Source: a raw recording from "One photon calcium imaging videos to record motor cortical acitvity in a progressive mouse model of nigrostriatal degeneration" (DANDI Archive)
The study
The authors use MitoPark mice, which gradually lose nigrostriatal dopamine neurons, and image primary motor cortex (M1) repeatedly at several ages, alongside control mice, during a reach-to-grasp task.

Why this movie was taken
It is one of many recordings in a longitudinal collection comparing animals and ages; it was not picked for what it shows and may be uneventful. MitoPark mouse ncb1789, 16-week age point, freely moving; no reach times are given. Excitatory neurons (listed as layer 5 intratelencephalic) express viral CaMKII-GCaMP6f, brighter when calcium rises as a neuron fires. A head-mounted one-photon microscope views M1 from the side through a prism lens. Left: fluorescence with out-of-focus glow; any blood vessels look dark. Right: local dF/F of the same field, field-wide changes removed, each pixel zeroed at its 25th percentile, -0.3% (black) to +3.8% (white); active neurons flash bright, but vessel edges can also show with motion or width changes. Recorded at 20 Hz, 7 raw frames averaged per frame (about 0.35 s); 59.45 s excerpt from a much longer recording. No motion or bleaching correction; scale not recorded; orientation may be rotated or mirrored.

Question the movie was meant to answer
Which M1 neurons are active during the session, when and how strongly, for comparison across ages and with controls?

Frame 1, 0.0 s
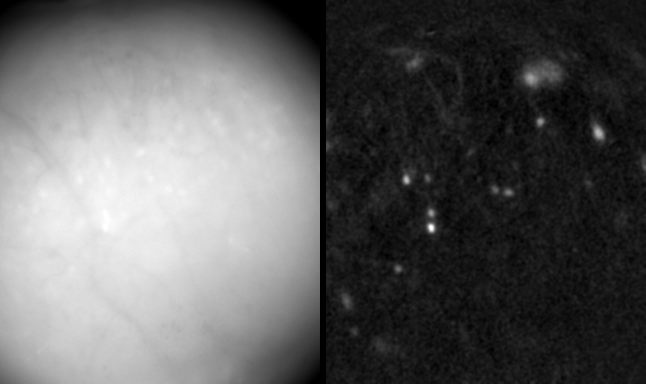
Sparse firing marks this patch of primary motor cortex as the excerpt opens: roughly a dozen compact, soma-sized sources stand above their own baselines while most of the field stays quiet. The cells are excitatory neurons, listed as layer 5 intratelencephalic, a class known to project to other cortical areas and to striatum on both sides. When such a neuron spikes, calcium enters through voltage-gated channels and binds GCaMP6f; the signal outlasts the spikes by hundreds of milliseconds, so this frame reports recent firing, not single spikes.

The strongest activity comes from one of two closely neighbouring cells, which also coincide with the brightest spot in raw fluorescence; another pair and several scattered cells are weaker. The broad, soft patch is probably out-of-focus cells or neuropil. Faint linear streaks probably trace vessel edges rather than neurites. Many raw bright spots have no dF/F counterpart, so those cells probably express the sensor but are near baseline now.

In MitoPark mice, mitochondrial failure progressively kills dopamine neurons, and other work places motor decline at around this age. Lost dopamine could alter M1 directly or through basal ganglia–thalamic input. The recording asks which neurons fire, when and how strongly; one frame cannot show a disease effect or link activity to reaching.

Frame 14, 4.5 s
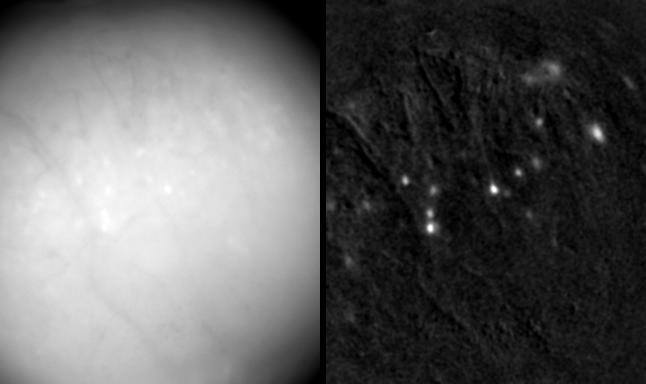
The active set turns over and partly returns within a few seconds, and distant cells share the return. The neighbouring pair and a third neuron a few cell widths away fade together from the start, then all three jump back at 2.4 s and are high again at 4.5 s. The fade probably reflects calcium clearance and sensor unbinding as spiking slows, and the jump renewed bursts. The elongated source, far across the field, sinks to its lowest at 2.1 s and recovers with them, but never goes quiet. Scattered light could couple the close pair but not cells this far apart, so the joint timing suggests shared input.

One neuron of the other pair takes a different course: it fades to near silence, then switches on by 2.1 s and is now also plain in raw fluorescence, while its partner stays weak. A cell on the opposite flank fires only briefly around 2 s.

Paired dark and light edges along vessels at 4.5 s indicate a small tissue shift, perhaps from movement, but several cells rose well before it, so it does not explain them. A faint process extending from the recruited soma could be an apical dendrite, though vessel edges make this uncertain.

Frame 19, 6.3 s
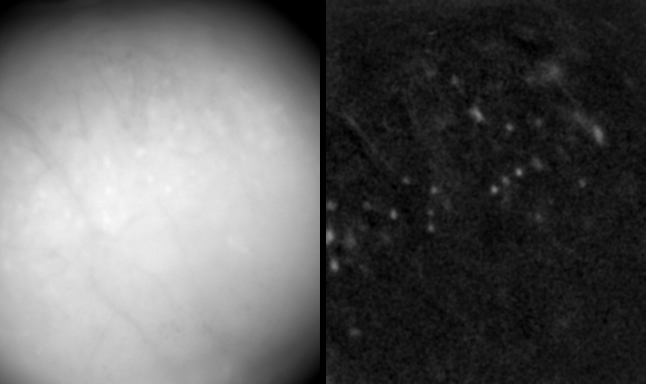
Activity passes from the strongly firing cells to a dispersed, weaker set. The neighbouring pair stays high until about 5.2 s, then fades together to near baseline; their continued decline over roughly a second probably reflects tapering spiking as well as calcium clearance and sensor unbinding. The recruited neuron fades from the start.

Meanwhile, two cells at the field's edge near the large vessel switch on abruptly at 4.9 s, and the lower one dips, then rises again as another cell beside it joins by 6.3 s. Two neurons farther up the field appear together at 5.6 s, but one soon weakens while the other persists, so a shared onset does not mean sustained co-firing. Another lights up beside the fading recruited cell at 6.3 s. The vessel-edge contrast has largely subsided by 5.6 s, so these later recruitments are unlikely to be movement.

The suspected apical dendrite disappears with the vessel edges while its soma is still active, so it was more likely a vessel edge. Staggered recruitment suggests changing input, but its link to behaviour is unknown.

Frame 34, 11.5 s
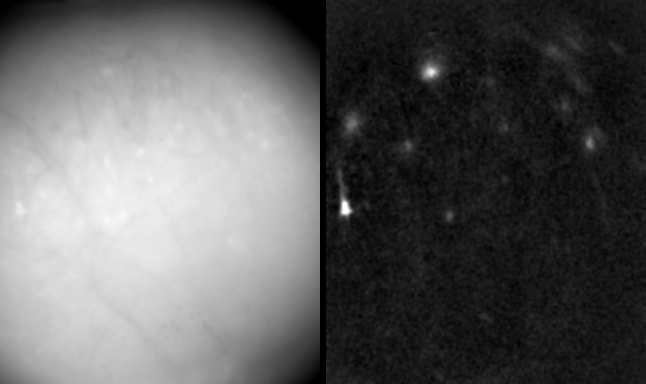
Activity moves through successive small groups, ending with one neuron firing strongly in an otherwise quiet field. As the dispersed set fades, a central cell rises from 7.0 s to a peak near 8.0 s. By 9.1 s it has dimmed but stays active while the neighbouring pair of the opening seconds fires again beside it. A cell just above the pair joins, and so does the distant elongated source, which also shared the pair's earlier timing. That repeat makes shared input to this group more likely than coincidence. These then wane, and two cells near the field's edge take over briefly at 9.4–9.8 s. Just beyond them, a faint cell at 10.5 s is intensely active by 11.5 s and plain in raw fluorescence, probably after a burst.

That neuron has a tapered soma and a bright process, probably its apical dendrite filled with calcium during the burst. It appears after the vessel-edge contrast of 9.8–10.5 s has subsided, so not every streak here need be a vessel edge.

A broader upper source is active at 8.0 s, falls to about half by 10.5 s, then returns more strongly by 11.5 s. A soft source active with it at 8.0 s does not return, so one joint episode did not commit the two to firing together.

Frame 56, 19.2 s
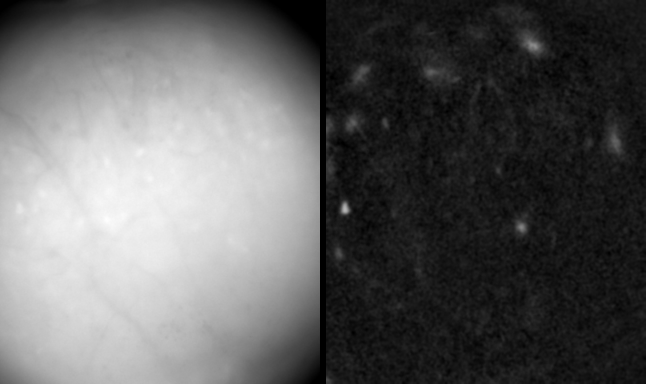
One neuron holds a prolonged active state in two waves while the cells around it take turns. The tapered neuron is intensely bright at 11.5–11.9 s, sags by 12.6 s to about half its first rise in raw fluorescence, then climbs to a larger second wave that peaks near 15.7 s. From about 16.4 s it declines, although display saturation hides this until after 17.8 s, and it is clearly dimmer by 19.2 s. GCaMP6f decays far faster than this, so the cell probably kept spiking in bursts that thinned out.

The 12.6 s sag is shared by the broad upper source and by a weak neighbour of that source, and all three rebound by 13.3 s while the tissue is still. Such widely spaced cells pausing together suggests a common drop in input.

The tapered cell's process dims and returns with its soma across the pause, as its own apical dendrite should. After 16.1 s it fades faster than the soma and is nearly gone by 17.8 s. That fits a thin dendrite clearing calcium more quickly; in other work on layer 5 neurons, dendritic signals also decay faster than somatic ones (PMC6974354).

The upper neighbour peaks at 13.6–14.0 s, then both upper sources decline as a small cell between them appears at 16.8 s. By 19.2 s only a diffuse patch remains there, while a different neuron deeper in the field has lit up.

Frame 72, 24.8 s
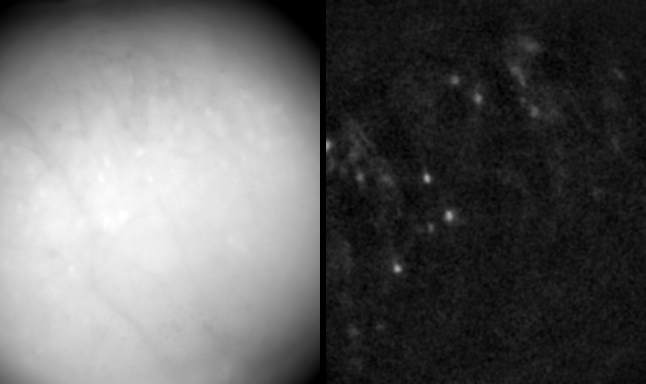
The prolonged state ends and several neurons fire in two rounds about 4.5 s apart. The tapered neuron fades out by 23.1 s, its raw fluorescence spot following. The fade takes about 4 s, slower than GCaMP6f clearance alone, so its spiking probably tapered off rather than stopping at once.

Three separated cells in its half of the field switch on by 20.3 s; one of them belongs to the neighbouring pair that led the opening seconds. The lowest drops out by 22.0 s and the other two fade soon after, but all three are active again at 24.8 s. Their return strengthens the case for shared input, and their unequal decays suggest cell-specific spiking. A small tissue shift accompanies the first round, but the tissue is almost still at the second, so movement cannot account for the recurrence.

Between the rounds, another neuron appears abruptly at 22.0 s and decays smoothly, vanishing by 24.8 s, which fits a brief burst better than sustained firing. A different cell, detectable at 23.8 s, peaks at 24.5 s just ahead of the second round and is one of its strongest members, now visible in raw fluorescence too. The group is thus partly reused rather than replayed exactly.

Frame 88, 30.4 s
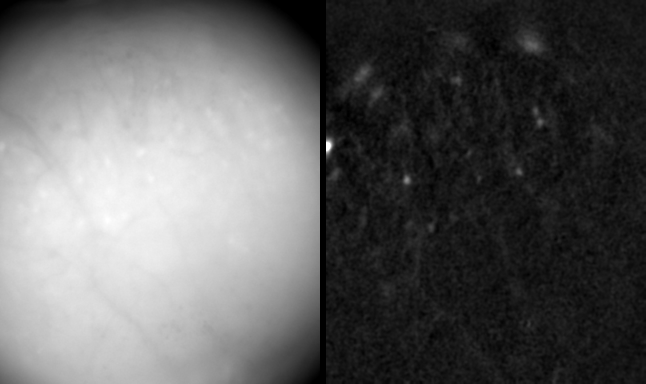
A partly shared ensemble fires again and widens, then gives way to other cells. Three separated neurons active at 24.8 s, including the lowest, dim or vanish by 25.9–26.6 s, then return together from 26.9 s and peak at 27.3 s. Two neurons higher in the field peak within the same 0.35 s, one of them among the brightest cells of the round, while the strongest central cell of the earlier round fades without returning. Joint timing across such distances supports shared input, while the changed membership suggests each cell's own drive or excitability decides whether it joins.

The large vessel's segment brightens most at 26.2–26.6 s, when the three cells are weakest, and fades as they return. Vessel-edge artefact therefore cannot easily explain this round. Somata hold position meanwhile, so the vessel probably narrowed, letting more fluorescence through, although a slight focus shift is possible.

By 28.7 s the ensemble has waned. A separate neuron beside one former member fires at 28.3 s, dims, and returns at 30.1 s, while another flares briefly. A cell cut by the field's edge stays active throughout and ends intensely bright, also plain in raw fluorescence, suggesting sustained or repeated spiking. The broad upper source also recovers.

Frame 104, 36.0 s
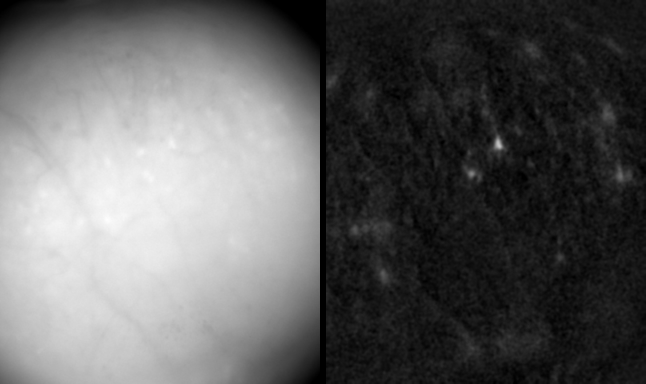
Activity passes through another chain of short-lived groups, the fullest reusing cells of the opening seconds. The cell cut by the field's edge falls to a dim plateau over about 2 s and the broad upper source wanes with it. At 31.8 s a central neuron that had been weakly active jumps, and stays near its peak to 32.5 s. A close neighbour and a stacked pair join it, while a cell farther across builds to a peak at 32.9 s. The stacked pair is the one that fired at 0–5 s and 9 s, and the central neuron was also active with it in the opening seconds. The return of these cells makes a shared drive more likely. The close neighbour is nearly gone by 33.2 s while the others persist, so joint onset again does not mean equal firing. Different cells take over by 34.3 s, including one directly below the fading central neuron.

Dark vessel edges at 35.0 s suggest movement or a change in vessel width as most of these signals weaken, so some of that loss may be optical. By 36.0 s a neuron with a tapered soma is bright, and also plain in raw fluorescence, probably after a burst. The faint line from its tip may be its apical dendrite, but similar streaks nearby leave this uncertain. A soft patch beside it has given way to a compact cell, through new firing or a slight focus shift.

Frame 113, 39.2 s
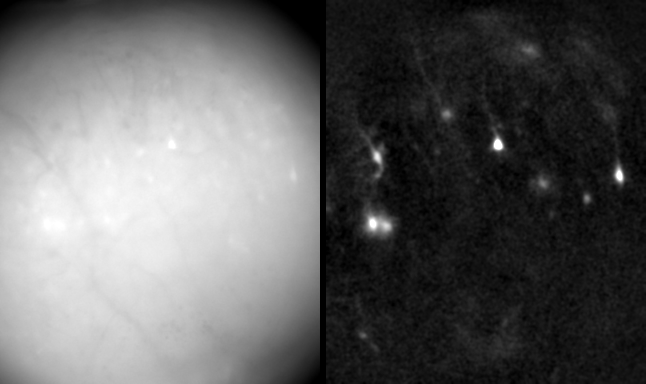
Activity builds into a strong co-active set, and several neurons now show their dendrites as well as their somata. The tapered neuron strengthens to 39.2 s, probably through repeated spiking, while the compact cell beside it fades by 37.8 s. A neuron far to its side, near the field's edge, has risen with it since 36 s. Both dip at 36.8 s and rebound together, which suggests shared drive. The edge neuron then sinks to 38.5 s while the tapered cell stays bright, and recovers strongly by 39.2 s. As it sinks, a cell near it peaks at 38.8 s; others in that small group wane. A soft patch across the field brightens from 36.8 s and resolves into two adjacent cells, also plain in raw fluorescence.

Another neuron switches on abruptly between 38.5 and 39.2 s, with an ascending process and a curved one below, possibly a basal dendrite or an overlapping cell. At 39.2 s, three active somata have thin processes running roughly the same way. This fits aligned apical dendrites and supports that reading for the tapered neuron, whose process faded around 37.8–38.1 s and then returned. A similar line above an upper central soma follows a thin vessel, so it is not counted. Calcium entry during bursts probably reveals the processes, though a slight focus shift could help.

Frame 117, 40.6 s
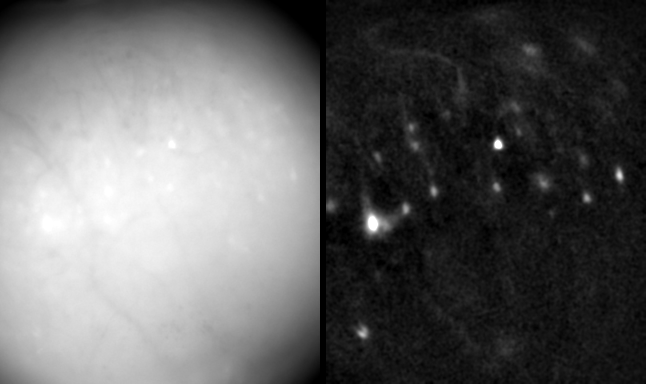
The strong co-active set hands over to many weaker neurons, with dendrites dimming before their somata. The tapered neuron's process fades from its far end toward the soma and is gone by 40.6 s, while the soma barely dims even in raw fluorescence, so display saturation does not create the order. The bright edge neuron loses its process by about 40.2 s. This again fits thin dendrites clearing calcium faster, or bursts weakening while somatic spiking continues. The neuron with the curved lower process fades steadily together with that process, so the two probably belong to one cell.

In the adjacent pair, one cell intensifies as its partner dims, so they share onset but not firing. A process rises beside the intensifying cell by 39.9 s, though which cell it belongs to is unclear. A distant lower cell also strengthens early. From 40.2 s, small somata appear between these cells, including a stacked pair by 40.6 s, suggesting a new wave of input.

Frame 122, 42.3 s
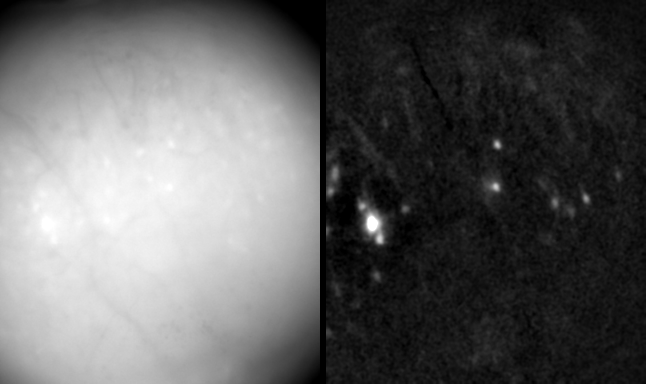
Activity drains from the dispersed wave and concentrates in a local cluster around one persistently firing neuron. The small somata, including the stacked pair, are nearly gone by 41.3 s; the lower cell vanishes by 42.0 s. The tapered neuron dims steadily, in raw fluorescence too, as expected when its spiking slows and calcium clears.

The strong member of the adjacent pair stays saturated in both views, so it probably keeps spiking but its true strength is hidden. A neighbour directly above it is diffuse at 40.9 s, intense by 41.3 s and plain in raw fluorescence, then weakens as another directly below switches on at 42.0 s and strengthens. The process rising from the cluster passes through the upper neighbour's position, so it may be that cell's dendrite. Meanwhile, two cells at the nearby edge emerge, and a central cell dips and recovers. This staggering suggests local drive with cell-specific timing, though scattered light blurs the cluster.

Two upper vessel segments flip from bright to dark within 0.35 s at 40.9 s while the tissue around them hardly moves. Movement is therefore unlikely, and a change in their width or red-cell content is probable. The flip is confined to those segments, so it should not account for the cells' losses.

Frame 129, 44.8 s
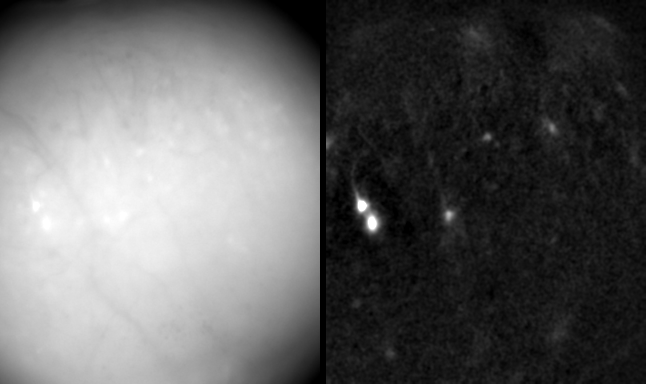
The local cluster narrows to two neighbouring neurons as most other cells fall quiet, showing that its members are driven separately. The lower neighbour peaks near 42.7 s and fades over the next second or so. The upper one, weak until then, restarts at 43.8 s and saturates by 44.4 s, probably through a new burst. The central cell between them is clipped in both views, but the glow at the rim of its raw fluorescence spot peaks near 43.4 s and is weaker at 44.8 s, so its spiking is probably already slowing.

As the upper neighbour restarts, a long curved process fills out from its tip, supporting its assignment as that cell's apical dendrite. A shorter process beside it at 42.7–43.0 s, when this soma is dim, may belong to the central cell.

Elsewhere, edge and central cells fade, and a lower cell flares at 42.7 s, then decays. A neuron across the large vessel switches on by 44.4 s and strengthens, also in raw fluorescence, while another emerges farther across. Vessel edges return briefly at 44.4 s, but the first of these cells keeps brightening as they subside, so movement does not explain it.

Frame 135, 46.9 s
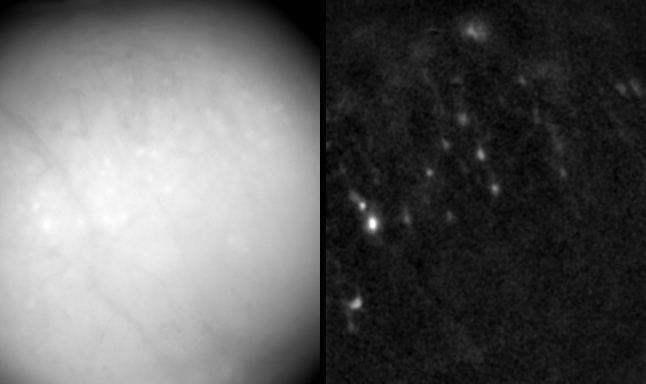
The two-neuron cluster winds down as a dispersed set takes over. The upper neighbour's curved process is reduced to a stub by 45.1 s, while its soma is still at full brightness, and is gone by about 46.2 s as the soma fades from saturation and dims in raw fluorescence too. This again fits dendritic calcium clearing before somatic calcium as bursting ends. The central cell still looks saturated, but the rim of its raw fluorescence spot falls steadily. It is probably spiking less and less; a decline spread over seconds is too slow for the sensor alone.

The neuron across the large vessel peaks at 45.1 s and fades. A lower cell switches on at 45.1 s, wanes by 46.5 s, then rebounds by 46.9 s, probably through a second burst.

Cells farther up join from 45.5 s, and the broad upper source recovers from 45.8 s. One neuron peaks at 46.2 s beneath a faint streak. By 46.9 s another soma has appeared along that streak, so which cell owns it is unclear. Several more cells appear at 46.9 s while vessel edges are mostly quiet, suggesting a new wave of input rather than movement.

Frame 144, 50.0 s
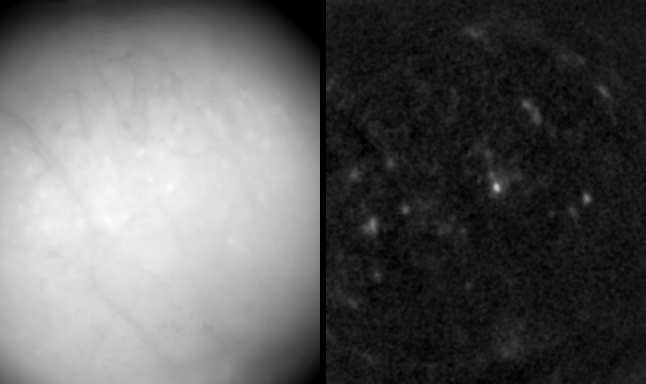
The long-firing central cell of the local cluster finally winds down, while activity elsewhere collapses and then restarts in a partly different set. That cell declines over about 3 s, leaving a diffuse glow, and its raw fluorescence spot fades too. This is slow for GCaMP6f clearance alone, so its spiking probably tapered. The upper neighbour and the lower cell fade alongside it.

The dispersed wave of 46.9 s ends faster, mostly within 0.7 s. Vessel-edge contrast appears as it does, so movement or a focus shift may have hastened the loss.

One member of that wave returns by 49.7 s and is the strongest cell at 50.0 s, also clear in raw fluorescence, probably after a new burst. The faint process above it may be its dendrite, but it leads toward another wave member's position. A distant neuron fires at 47.6 s, weakens, then recovers at 49.3 s while the tissue is nearly still, and an adjacent pair emerges by 50.0 s. Vessel edges return sharply at 49.7 s and ease by 50.0 s. The returning wave member keeps strengthening as they ease, so it is probably real firing, but cells first seen at 49.7 s are less certain.

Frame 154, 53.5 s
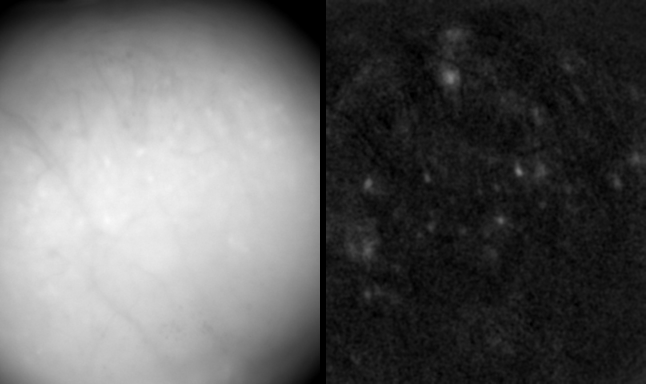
The strongest neuron winds down while many weaker cells are recruited, and by 53.5 s a largely new set is active. The strongest cell is already dimmer at 50.7 s but stays detectable through 52.8 s before essentially vanishing, with its raw fluorescence spot lost too. That is longer than one GCaMP6f transient should last, so weak spiking probably continued. A small side-by-side pair keeps its position from 50.7 to 52.8 s, then fades, suggesting shared input.

Strong vessel-edge contrast at 50.7 s coincides with a two-lobed source stretching into a streak, so that shape is probably motion blur rather than dendrite. Edges return around 51.8–52.8 s, making some faint recruits in that period uncertain. They are quieter at 53.5 s, when a broad upper source brightens and a central neuron appears beside a softer one, so new firing is likely there.

One caution on the 50.0 s process: a compact soma-like spot at its upper end at 51.8–52.5 s suggests at least part of it was another cell.

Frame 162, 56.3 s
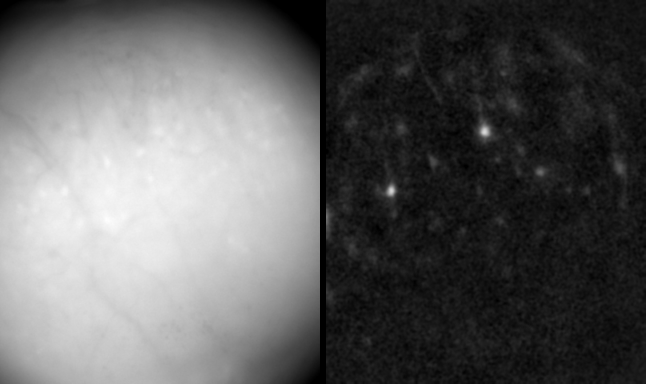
A weak, distributed set of neurons gives way to two separate cells that fire strongly together. The broad upper source peaks near 53.9 s and fades over about 2 s. A vertical chain of small somata beside the large vessel lights up by 53.9 s, and several weaker cells across that vessel join by 54.6 s. The chain includes the stacked pair that led the opening seconds and fired again near 9 and 32 s, so this group is still being recruited together late in the recording. It largely dims by 55.3 s as vessel-edge contrast surges, so movement or a focus shift may have hastened its loss.

The two strong neurons, near baseline at 55.3 s, are bright by 56.0 s and stronger still at 56.3 s, when most vessel edges have subsided. Both are also plain in raw fluorescence, so bursts are likelier than artefact. Their near-joint onset suggests shared input, perhaps linked to the preceding movement, though one coincidence cannot show that: the lower one had already fired weakly alone at 54.6 s. Faint processes rise from both somata, consistent with calcium-filled apical dendrites; the one below the lower soma could be a basal dendrite or another cell.

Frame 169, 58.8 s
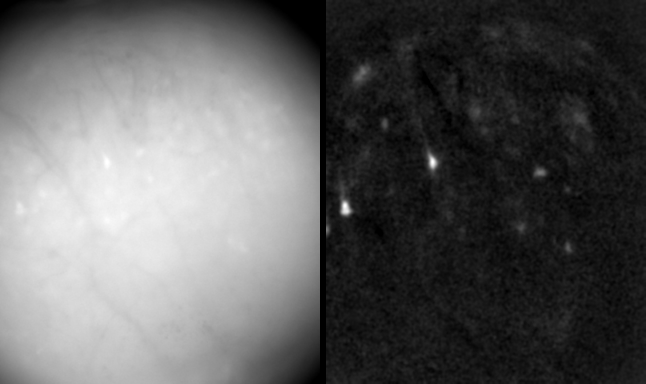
The two co-firing neurons wind down and others take over, so strong activity moves to different cells rather than spreading. The earlier pair is dimmer by 56.7 s and mostly gone by 58.1 s. Their tails fit GCaMP6f clearance after a burst, although strong vessel-edge contrast at 56.7 s may exaggerate the first drop. A distant cell peaks at 57.0–57.4 s and is below half by 58.1 s, as expected after a brief burst.

The edge neuron, with a broad-based soma, emerges at 56.7 s and strengthens to 57.4 s. It sags at 57.7–58.1 s just as a cell cut by the border below it flares, then surges again at 58.4 s as that cell fades. Opposite changes in such close neighbours argue for separate bursts rather than a focus shift. The central tapered neuron, weak until about 57.4 s, climbs steeply from 58.1 to 58.8 s. The edge neuron and the tapered neuron are plain in raw fluorescence by 58.8 s, which supports real bursts.

The tapered cell's process appears as its soma peaks, beside a vessel edge that was already dark. It is therefore probably a calcium-filled apical dendrite, as is the edge neuron's process.

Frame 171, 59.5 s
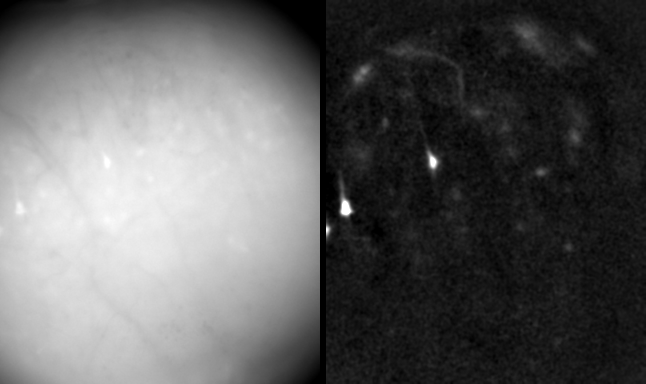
The two recruited neurons keep firing as the excerpt ends, and a third at their edge of the field fires again while weaker cells on the far side fade. The edge neuron intensifies to saturation by 59.1 s and its process sharpens with it. The tapered neuron also strengthens slightly and holds, so both probably continue bursting. The third cell, cut by the border just below the edge neuron, had flared at 57.7 s and faded. It jumps again by 59.5 s and now shows in raw fluorescence, this time while its neighbour is also bright. The two can therefore fire either apart or together.

The vessel edge beside the tapered neuron's process flips from dark to bright by 59.1 s and is lost by 59.5 s, yet the process stays attached to its soma. That strengthens the apical dendrite reading. The long curved line that appears at 59.5 s follows a thin vessel that also flipped between bright and dark near 40.6–40.9 s. The tissue is almost still at 59.5 s, so the line probably reflects a change in that vessel's width or red-cell content rather than movement or a dendrite. Broad upper patches also brighten, probably out-of-focus activity.

